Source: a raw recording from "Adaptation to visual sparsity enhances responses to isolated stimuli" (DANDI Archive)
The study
The authors image genetically targeted neurons in the optic lobe of living, head-fixed flies viewing light and dark patterns, and ask whether and how responses depend on stimulus sparsity, that is, whether contrast changes are rare and isolated or dense. The optic lobe has repeating columns; neighbouring columns serve neighbouring points of the visual field.

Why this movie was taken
It is one of many recordings across cell types, not chosen for its content. It shows Mi1 neurons, ON-pathway medulla cells, expressing GCaMP6f (brighter = more calcium; listed genotype +;UASGC6f;R19F01) in a female, 2-7 days old. Single plane; one minute starting 13.0 min into a 15 min recording; 195 frames, each averaging 4 raw frames, about 0.31 s apart (using 13 frames/s; the file also states 3). Top: background-subtracted fluorescence. Bottom: difference from each pixel's clip median (grey none, white brighter, black dimmer), so it is not a pre-stimulus baseline. Stimulus identity and timing are not recorded; spatial scale is unknown; orientation may be rotated or mirrored. Speckle is photon noise; paired black and white edges may be motion, faint stripes stray stimulus light. Bleaching was not corrected.

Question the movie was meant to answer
Does Mi1 calcium change during visual stimulation, and if so when, where and in which direction?

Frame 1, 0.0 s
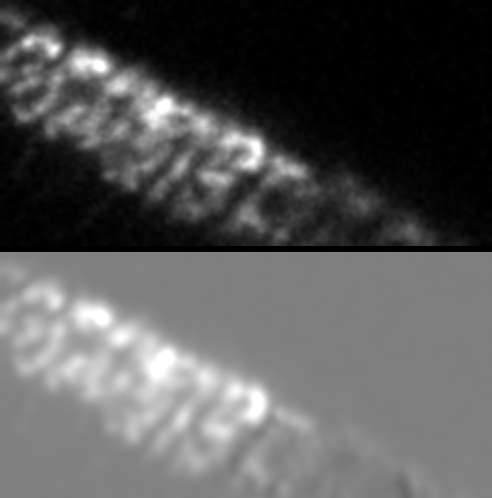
Mi1 neurons repeat once per column across the medulla, each reporting light changes at one point in the fly's view. From other work, photoreceptors drive lamina cell L1, which releases glutamate that inhibits Mi1. When light rises, L1 hyperpolarizes and that inhibition lifts, so Mi1 depolarizes, calcium enters, and it passes a cholinergic ON signal to the motion-detecting T4 dendrites. L1 is not the only route: Mi1 that lacks the glutamate-gated channel GluClα still responds to light, and GABA receptors contribute to the response [PMC6845231]. GCaMP6f reports the calcium, smoothed by its own kinetics and the 0.31 s sampling. The experiment asks whether these columns respond to contrast changes, and whether they do so singly or together.

Here the Mi1 processes form a slanted band of repeating loops and clumps, brightest along one margin, with thinner strands crossing toward the other. These are probably neighbouring columnar arbors within one or two medulla layers, though which layers cannot be told from this plane.

The clip opens with calcium already high in most columns: nearly the whole upper-left and middle band, across its depth, sits about 60 to 115% above its clip median. The arbors at the lower-right end are dim and near their median, so the elevation is widespread but not uniform. That fits a bright or dense stimulus covering many columns, but shared spontaneous activity or a focus shift could also contribute. One frame cannot show whether calcium is rising or falling.

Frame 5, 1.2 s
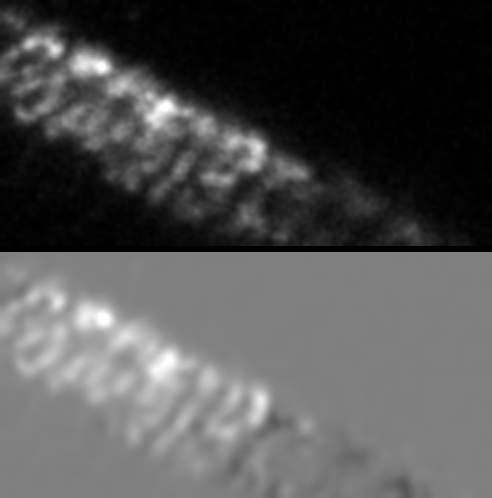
Calcium is now falling in the Mi1 columns, in most of them together but not at the same rate. Activity holds nearly steady through 0.6 s, then drops by 0.9 and 1.2 s. The looped arbor in the middle of the band, its deeper limb and the thin strands crossing the band lose most, the loop going from about 90% to under 50% above its median. The mid-band clump and the marginal clumps toward the upper-left lose less. All of these columns still sit well above their clip median, so this is a partial decline.

GCaMP6f usually decays within several hundred milliseconds, so the remaining signal probably reflects calcium still entering, not just indicator left over from a finished event. One possibility is that L1's glutamatergic inhibition is returning as the light dims or the Mi1 response adapts, but without stimulus timing this is a guess. The arbors at the lower-right end fall too, to about a quarter or a third below their median. Patchy dark edges there, with a slight shift of the arbors, suggest some tissue movement adds to the picture.

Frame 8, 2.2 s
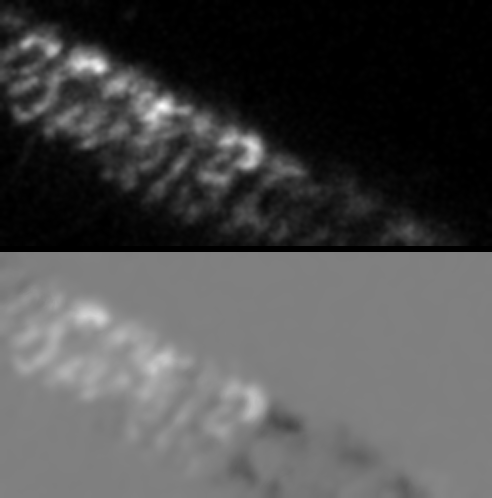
Calcium keeps draining from the Mi1 columns, and the decline now includes the arbors toward the upper-left end, which had lagged. The loops at that end fall to about 10% above median, while the clumps along the bright margin and the crossing strands in the middle fade stepwise from 1.2 to 2.2 s. Most columns still sit above median. One looped arbor at the boundary with the dim end levels off at 30 to 40% above median from 1.5 to 2.2 s, and one upper-left marginal clump is similar, so columns do not all decline equally.

The fall has now lasted over a second, longer than GCaMP6f decay alone would usually take. Excitatory drive is therefore probably being withdrawn gradually, through adaptation or returning L1 inhibition, rather than stopping at once. In other flies, Mi1 calcium after a light step relaxes to a plateau within about 2 s [PMC6845231], so a steady stimulus could give a decline at this speed.

The marginal clump beside the loop and the nearer lower-right arbor sink further, to a third or more below median, while the farther lower-right arbor has levelled off. The tissue has shifted little since 1.5 s, so a small sideways movement would not explain dimming across so many columns; a focus change could contribute.

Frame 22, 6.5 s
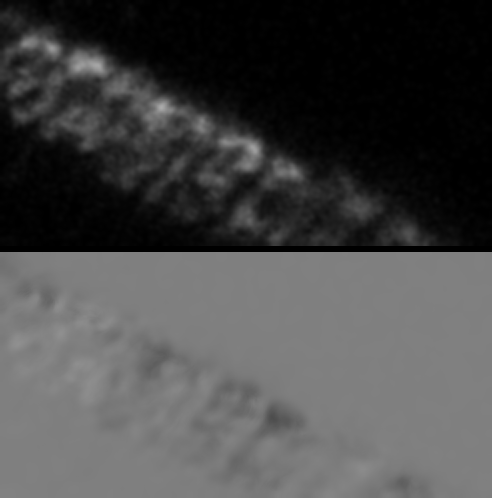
The Mi1 columns do not simply run down: calcium drains, partly recovers and drains again, with neighbouring groups of columns differing in timing. By 2.8 s the middle columns, including the looped arbor that had held its signal, fall to or below median while the lower-right arbors brighten. The middle partly recovers at 3.7 s, then sinks by 4.9 s, while the upper-left columns and their marginal clump stay elevated. At 5.8 s calcium is up again across most columns, the looped arbor included; by 6.5 s nearly all are near or below median.

This weakens my earlier idea of one gradual withdrawal of drive. Repeated disinhibition from L1, as light changes reach different parts of the view, would fit better, each drop following GCaMP6f decay. The opposite changes at 2.8 s argue against a uniform brightness change, though tilt or focus drift could contribute, and spontaneous activity remains possible without stimulus timing.

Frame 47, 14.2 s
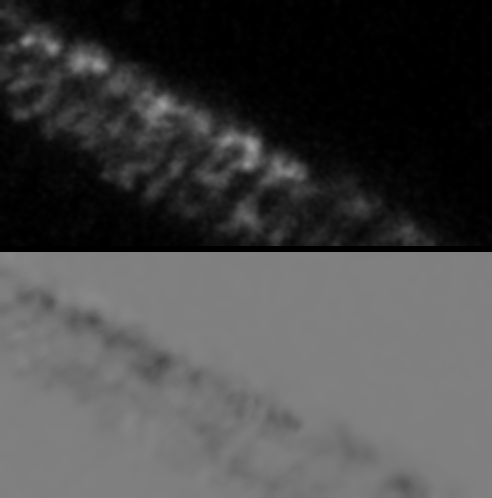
Calcium rises in some Mi1 columns and then settles low across the row, apart from a brief burst in one looped arbor. The first rise centres on the upper-left half: the marginal clump near that end climbs from 7.1 s, and by 8.3 to 8.6 s the mid-band clump and its neighbours are up by a fifth to nearly a third. The rise weakens by 8.9 s and is gone by 10.5 s, as the looped arbor and its neighbours dip. That arbor is back near median at 11.1 to 11.4 s as the upper-left margin starts a longer fall.

At 13.2 to 13.5 s the loop and its deeper limb brighten together to about 20% above median, while the margin on both sides stays low. The burst is gone within the next sample. Both parts of one looped arbor rise and fall without their neighbours, so this probably reports one column, or a very small group, responding to a local light change. GCaMP6f decay would account for the quick ending. By 14.2 s nearly the whole band, mid-band clump included, sits below median.

The staggered timing fits L1 inhibition lifting and returning at different points of the view, though spontaneous activity is possible. The deeper strands look less changed than the margin, but in proportion to their brightness they fall by a similar amount, so this shows no difference between layers. Bleaching would leave early frames above median, so it cannot explain this low. Striped edges at 7.7 and 8.3 s, and on alternate frames from 12.6 s, come with tissue shifts, and a focus change could add to the dimming.

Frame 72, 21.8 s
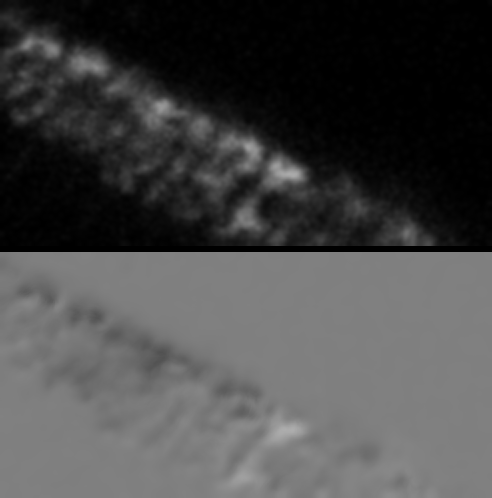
Calcium rises in small groups of Mi1 columns, one after another, while most of the row stays low. The low first deepens, with the mid-band marginal clump darkest at about 16.6 s. It eases at 17.8 s, mainly toward the lower-right half, where the nearer lower-right arbor is briefly above median at 18.2 s. The looped arbor and its deeper limb then rise to about 20% above median from 18.5 to 19.1 s, and lose this by 19.7 s. The marginal clump beside the loop brightens slightly at 20.3 s and sinks with the rest of the row by 21.2 s. Within one sample, at 21.5 s, that clump and the branched strand deep to it jump from well below median to about 16% above it, and they hold through 21.8 s.

Mi1 is known to arborize in several medulla layers, so the paired rise could be one column, or close neighbours, depolarizing along their depth. Local release from L1 inhibition would explain it, and the handover between neighbours might reflect contrast changing at adjacent points of view, though one sequence cannot establish a moving stimulus. The tissue shifts at 20.3 and 20.9 s, which makes the small rise at 20.3 s less certain. It is almost back in place at 21.5 and 21.8 s, when the clump is clearly brighter in the fluorescence itself.

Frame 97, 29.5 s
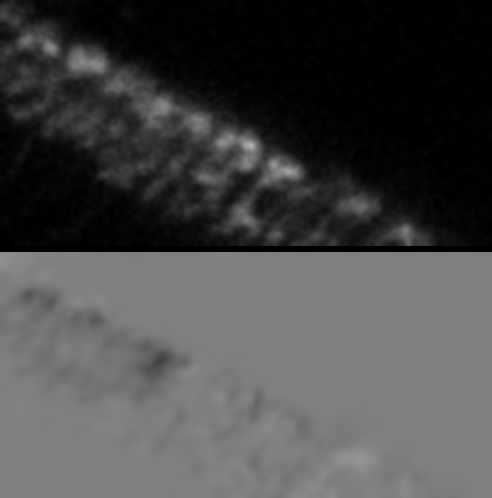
Calcium sinks to a deep low in the upper-left half of the Mi1 row and holds there for about six seconds. The local rise lasts until 22.8 s, then ends in one sample at 23.1 s as every other column dims too, and the clump and its deeper strand are well below median by 24.3 s. From 23.1 to 29.2 s the upper-left margin and mid-band clump mostly lie a third to three fifths below median, lowest near 25.5 s. These columns have been continuously below median since about 11 s, so this deepens a long low rather than starting one. Columns toward the lower-right end stay closer to median, and the farthest arbor there rises about a fifth above it at 26.2 and 27.1 s. At 29.5 s the middle columns return to median and the nearer lower-right arbor rises above it. The upper-left columns recover only partly, and the mid-band clump stays about 30% below.

A low this long outlasts GCaMP6f decay, so it probably reflects sustained low calcium entry, perhaps from persistent L1 inhibition in columns viewing a darker region. The step at 29.5 s would then be disinhibition as light rises, though spontaneous activity could do the same. The tissue shifts on some frames from 24.0 s, most from 25.5 to 28.6 s, and the arbors change slightly in appearance, so a focus change may deepen the low. But the low begins before that shift and is still there at 28.9 s when the arbors are back in place.

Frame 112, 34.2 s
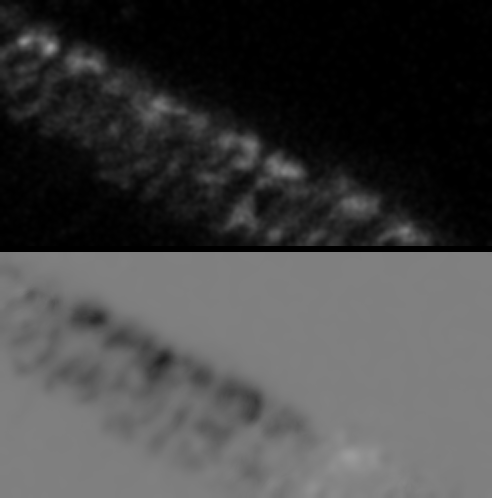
Calcium rises twice, briefly, in a few Mi1 columns, then drops across most of the row. The looped arbor dips at 31.1 s. The marginal clump beside the loop and its deeper branched strand rise together at 31.7 s, to 10 to 20% above median, as short strands toward the lower-right end brighten by 32.0 s. They fade by 32.3 s, then climb again, more strongly, at 32.9 and 33.2 s. This is the same pairing as at 21.8 s, which supports one column or close neighbours being active along their depth.

Within the next second that rise is gone, and by 34.2 s the looped arbor and middle margin fall to about 40% below median, joining most upper-left columns, which stayed low throughout.

The drop is fast enough for GCaMP6f decay after calcium entry stops, perhaps because L1 inhibition returns in many columns as light falls. The nearer lower-right arbor does the opposite: it climbs from slightly below median at 33.5 s to about 30% above it at 34.2 s. That argues against uniform dimming and slow bleaching. The tissue shifts at 33.8 s but is nearly back in place at 34.2 s, so movement does not explain the drop; uneven focus change or shared spontaneous activity remains possible.

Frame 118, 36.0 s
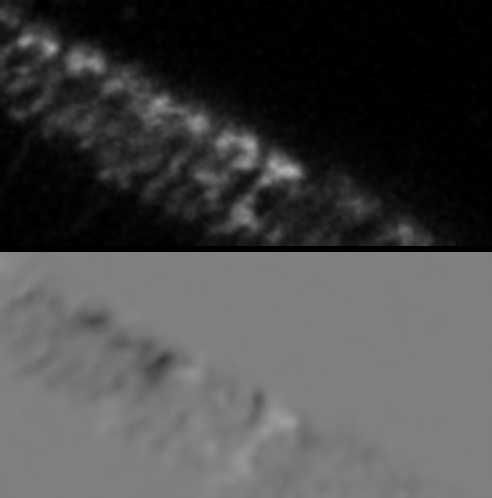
Calcium returns to the middle Mi1 columns in pieces, while the lower-right arbor that had been raised loses its signal. The low across the row persists through 34.8 s. Strands deep to the looped arbor brighten at 35.1 s, mostly fading by 35.4 s. The tissue is nearly still then, so this looks like a brief local calcium rise rather than movement. By 35.7 s a small marginal clump between the mid-band clump and the loop is above median, and by 36.0 s the clump beside the loop and its deeper branched strand rise together, while the loop itself returns near median.

That pair has now risen together at least four times (21.5, 31.7, 32.9 and 36.0 s), strengthening the case for one column or close neighbours depolarizing along their depth. Release from L1 inhibition at that point of view would explain it, though spontaneous activity could too. The mid-band clump stays low despite an active neighbour, so drive differs over short distances. The loop's remaining dark edge is probably partly tissue shift, but sideways movement alone would not readily brighten both clump and strand.

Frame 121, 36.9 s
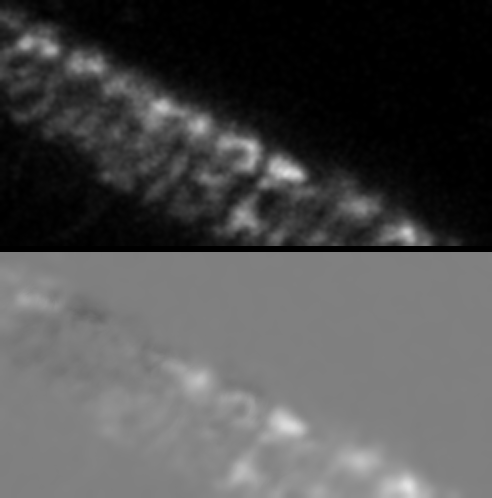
Calcium now rises across most of the Mi1 row, beginning toward the lower-right end. At 36.3 s two arbors there jump above median while the loop and upper-left columns sink further and the clump beside the loop weakens slightly. That clump then climbs at 36.6 s and more strongly at 36.9 s with its deeper strand, joined by the loop and the small marginal clump. The long-suppressed mid-band clump returns near median and the extreme upper-left arbor rises slightly above it, but the column between them still lags.

L1 inhibition lifting in one group of columns before another would explain this order, as if brightening reached neighbouring points of view in turn. The extreme upper-left arbor breaks a simple sweep, so a moving edge is only one possibility, beside patchy light changes or spontaneous activity. The opposite changes at 36.3 s argue against uniform focus drift, though tissue tilt could contribute. By 36.9 s the nearer lower-right arbor is already weakening while its farther neighbour strengthens, so these columns do not share one time course.

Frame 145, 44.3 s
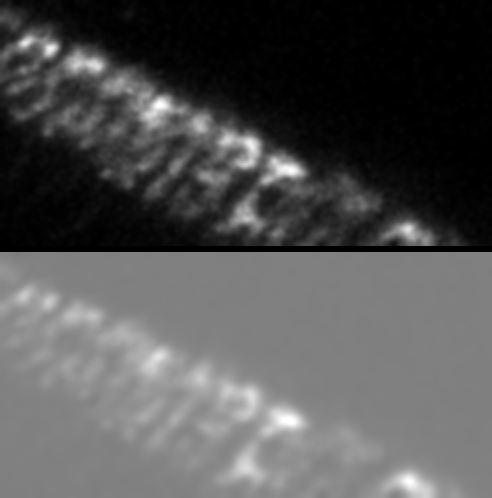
Calcium comes to be high in nearly the whole Mi1 row, with interruptions along the way. After 36.9 s the lagging upper-left columns and the mid-band clump edge above median by 37.5 s, slip back below it by 39.1 s, and rise again at 39.4 s with the loop. At 41.2 s almost every upper-left and middle column drops to or below median for one sample, while both lower-right arbors stay about double their median. The mid-band clump and loop are rising again at 43.1 s, and by 44.3 s the margin and deeper strands are up together. This is not a repeat of the opening seconds. The upper-left columns are now only 30 to 45% above median, while the clump beside the loop, its deeper strand and the farther lower-right arbor are much higher than they were then.

Widespread release from L1 inhibition would explain the rise, as would shared spontaneous activity. Drive still differs between columns: the nearer lower-right arbor peaks near 38.5 s and fades after 42.2 s, and the farther one stays high throughout. The clump beside the loop and its strand both hold about 45% above median at 39.1 s while upper-left columns are low, which adds to the case that they belong together. A level this high so late means bleaching does not dominate. Frames alternate slightly between crisp and soft, but that alternation changes brightness by only a few percent, so it does not account for the rise at 44.3 s.

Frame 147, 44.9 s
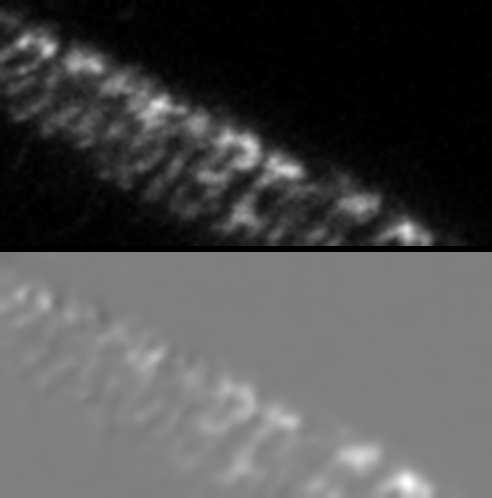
Calcium falls across most Mi1 columns just as one lower-right column switches back on. The decline starts by 44.6 s and deepens by 44.9 s along the upper-left margin, mid-band clump, crossing strands, and the clump beside the loop with its deeper strand. The loop loses less, and most columns stay above median, so drive has weakened without stopping everywhere. The nearer lower-right arbor, only about a third above median at 44.6 s, doubles it within one sample, and short strands deep to it rise more modestly, while its farther neighbour stays high.

That margin-plus-depth rise resembles the earlier pair beside the loop, and would fit one column, or close neighbours, depolarizing along their depth as L1 inhibition lifts there. Elsewhere the decline is compatible with GCaMP6f decay after calcium entry falls. Local brightening within a darker view could cause both, as could spontaneous activity. The arbors soften slightly at 44.6 s and barely move by 44.9 s, which is too little to explain the dimming, and a uniform focus change would not readily produce the opposite responses.

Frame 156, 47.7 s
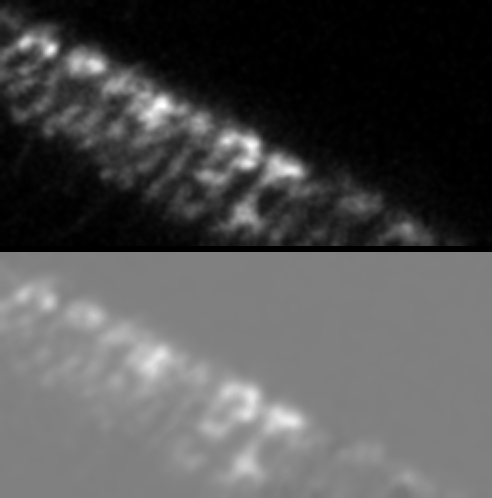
Calcium drains from the lower-right Mi1 columns and rebuilds in the rest of the row, reversing the pattern at 44.9 s. The nearer lower-right arbor, which had just switched on, is already fading by 45.5 s. Its farther neighbour follows, and both are near median by 46.8 s. That decline over more than a second is slower than GCaMP6f decay alone would usually be, so calcium entry probably tapers off.

The middle and upper-left columns rise by 45.8 s, sink through 46.2 and 46.8 s, then climb again. The clump beside the loop and its deeper strand fall furthest, to about 15% above median at 47.1 s. By 47.7 s the mid-band clump and loop are 50 to 60% above median and the clump with its strand about 70%, while the lower-right arbors have regained only about a quarter.

L1 inhibition returning at one region of view while lifting at another would explain this, as would spontaneous activity. At 45.8 s the middle brightens while the lower-right is fading, which argues against uniform focus drift, though tilt could contribute. The arbors look soft at 45.8 s, but the rise is several times larger than that softening usually brings, so it is probably real.

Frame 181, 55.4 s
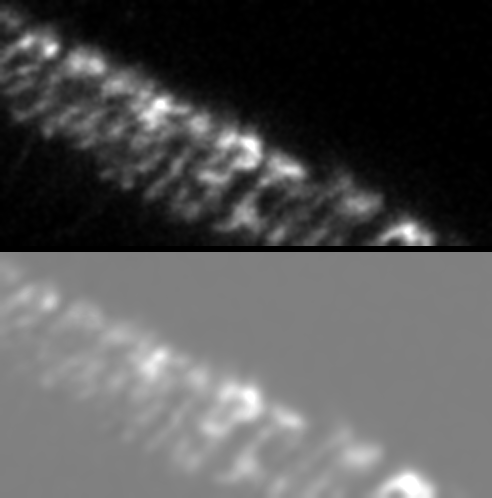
Calcium stays high across the middle and upper-left Mi1 columns for nearly eight seconds, while the lower-right columns pulse and then become active again with them. The row peaks at 52.0 to 52.3 s, when the loop reaches about 90% above median and the clump beside it, with its deeper strand, 85 to 105%. The farther lower-right arbor does not hold one level. It rises by 48.9 s, sinks by 50.5 s, and brightens again at 51.4 s and from 53.2 s. Between 54.2 and 54.8 s it climbs to over three times its median, and its nearer neighbour, which had mostly stayed lower, more than doubles its own, along with the strands deep to it. Both are easing by 55.4 s. The loop ends higher than at 47.7 s and the clump lower, with its strand about unchanged.

GCaMP6f decay cannot sustain this plateau, so calcium entry must be continuing or repeating. From other work, Mi1's response to a light step falls to a plateau within 2 s but does not vanish [PMC6845231]. Steady brightness could therefore hold part of this level, and the repeated peaks would fit fresh release from L1 inhibition with each brightening; raised spontaneous activity is also plausible. The upper-left dips at 50.2 and 54.2 s come with only slight tissue shift, so movement is at most a small part of them. The late rise runs against bleaching, though slow focus drift could help keep the row bright.

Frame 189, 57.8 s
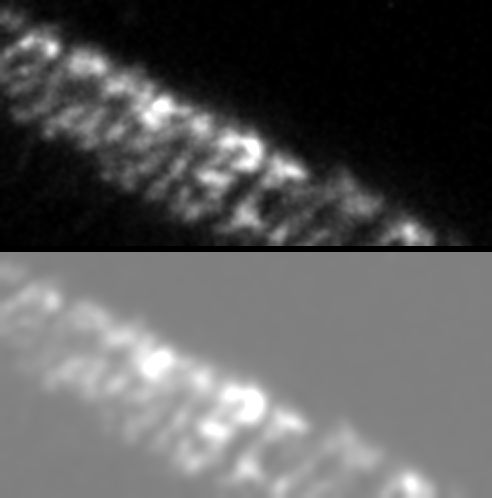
Calcium renews its high level in the Mi1 row rather than simply holding it. After a slight rise at 55.7 s, most middle and upper-left columns weaken to a low at 56.9 s, still above median. The mid-band clump then rebounds by 57.5 s, and the loop follows most strongly at 57.8 s, its deeper limb included. The clump beside the loop and its branched strand also dip and recover together, but so do most columns.

This favours repeated calcium entry over one sustained input: a dip within GCaMP6f decay time, then fresh drive, perhaps as L1 inhibition returns and lifts again with changing light. Shared spontaneous activity would also fit.

The two lower-right columns part company. The nearer arbor fades by 56.6 s and is back to about double its median by 57.5 s, with the strands deep to it, so it follows the rest of the row. The farther one brightens at 56.9 s, when the others are lowest, then declines as they rise. That opposite change argues against uniform focus drift, and the tissue barely moves through the dip.

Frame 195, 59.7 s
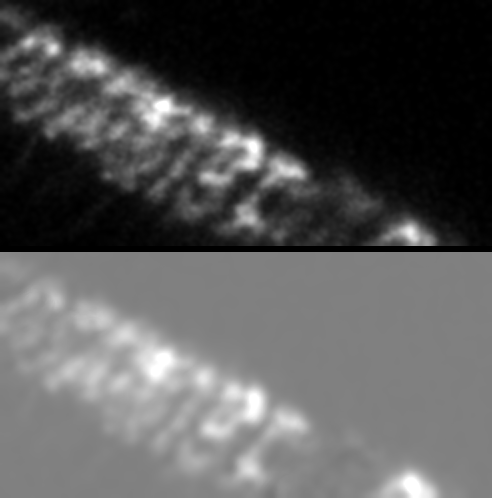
Calcium drains from one lower-right Mi1 group while activity continues on both sides of it. The nearer lower-right arbor and the short strands deep to it fade together from 57.8 s, coming close to median by 59.1 s and staying there. The farther arbor remains bright and is stronger at 59.7 s. The loop and its deeper limb lose part of their peak, while the mid-band clump and upper-left columns stay clearly above median.

The clump beside the loop and its branched strand soften by about a fifth by 59.4 s, then recover together in the last sample, while the strands next to them stay faded. This supports that pair sharing a column: over the whole minute their quick rises and falls are nearly identical, whereas other columns follow them only loosely. L1 inhibition returning at one point of view while neighbours stay disinhibited would explain the local fall, as would spontaneous activity; focus drift would not readily spare both sides.

Over the minute, Mi1 calcium rose and fell repeatedly, sometimes across the row and sometimes in a few columns. Without stimulus timing, these changes cannot be assigned to particular light or dark events.

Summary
Mi1 neurons repeat once per medulla column and carry local ON signals toward T4. From other work, brightening hyperpolarizes L1, which lifts its glutamatergic inhibition of Mi1 and lets calcium enter; GABAergic routes contribute too [PMC6845231]. Here, GCaMP6f reports calcium rising and falling repeatedly, at times across the row and at times in a few columns.

Calcium began high in most columns (0.0 s), fell over about two seconds, then partly recovered and fell again. The upper-left margin and mid-band clump were below median from about 11 s until 37 s, lowest near 25.5 s. Against that low, small groups rose briefly: the loop at 13.5 and 19.1 s, and the clump beside it with its deeper strand at 21.5, 31.7, 32.9 and 36.0 s. At 36.3 s the lower-right arbors jumped, activity spread along the row, and it was high nearly everywhere by 44.3 s. At 44.9 s a lower-right column switched back on as most others declined, and by 47.7 s that pattern had reversed. Calcium then stayed high, with dips, in the middle and upper-left columns until the end, while the lower-right arbors pulsed on their own time courses, strongest at 54.8 s. Changing L1 inhibition would explain this, as would spontaneous activity.

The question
The movie answers it partly. Mi1 calcium clearly changes, in both directions. Most columns are high at 0.0, 44.3 and 59.7 s, and there are broad lows at 14.2 and 34.2 s. Local rises appear at 13.5, 21.5, 32.9 and 36.0 s, in one looped arbor or in the clump beside it with its deeper strand, while the mid-band clump stays low. Opposite changes at 36.3 and 44.9 s, and the nearer lower-right arbor staying near median beside its bright neighbour at 59.7 s, argue against bleaching or uniform focus drift as the sole cause. The tissue shifted most from about 24 to 29 s and may have deepened that low, but the upper-left was also low at 35 to 36 s with the tissue back in place. Whether vision drove any change, and whether sparsity matters, is not answered, because stimulus identity and timing are missing.

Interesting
1. The clump beside the loop and the branched strand deep to it rose and fell almost identically all minute (correlation of their fast changes 0.97; 0.5 to 0.7 with most other columns), and the pixels that follow them form one stripe crossing the band. They are probably one Mi1 column, or close neighbours, depolarizing along their depth. The loop with its deeper limb, and the nearer lower-right arbor with its deep strands, pair in the same way. Confidence is fairly high that each stripe is a unit, lower that it is one cell. Sparse single-cell labelling with volumetric imaging would test it.

2. The lower-right columns changed almost independently of the rest rather than against it: over the minute their sample-to-sample changes showed almost no correlation with the others (0.06), with clear oppositions only at some moments (36.3, 44.9 and, for the farther arbor, 56.9 s). They may view a different part of the scene; an active inhibitory surround should have produced more consistent opposition. I am fairly sure of the independence and unsure of its cause. Receptive-field mapping with small flashes, with and without surround stimulation, would separate these ideas.

3. Most of the variance is slow, a fall and recovery over the whole minute that is deepest in the upper-left columns, far longer than GCaMP6f decay. Slow stimulus changes, or a behavioural state such as octopamine-linked arousal, could set this level. Confidence is low, since focus drift may add. Recording in darkness while tracking leg movement, with a calcium-independent reference fluorophore and octopamine neurons silenced, would test it.

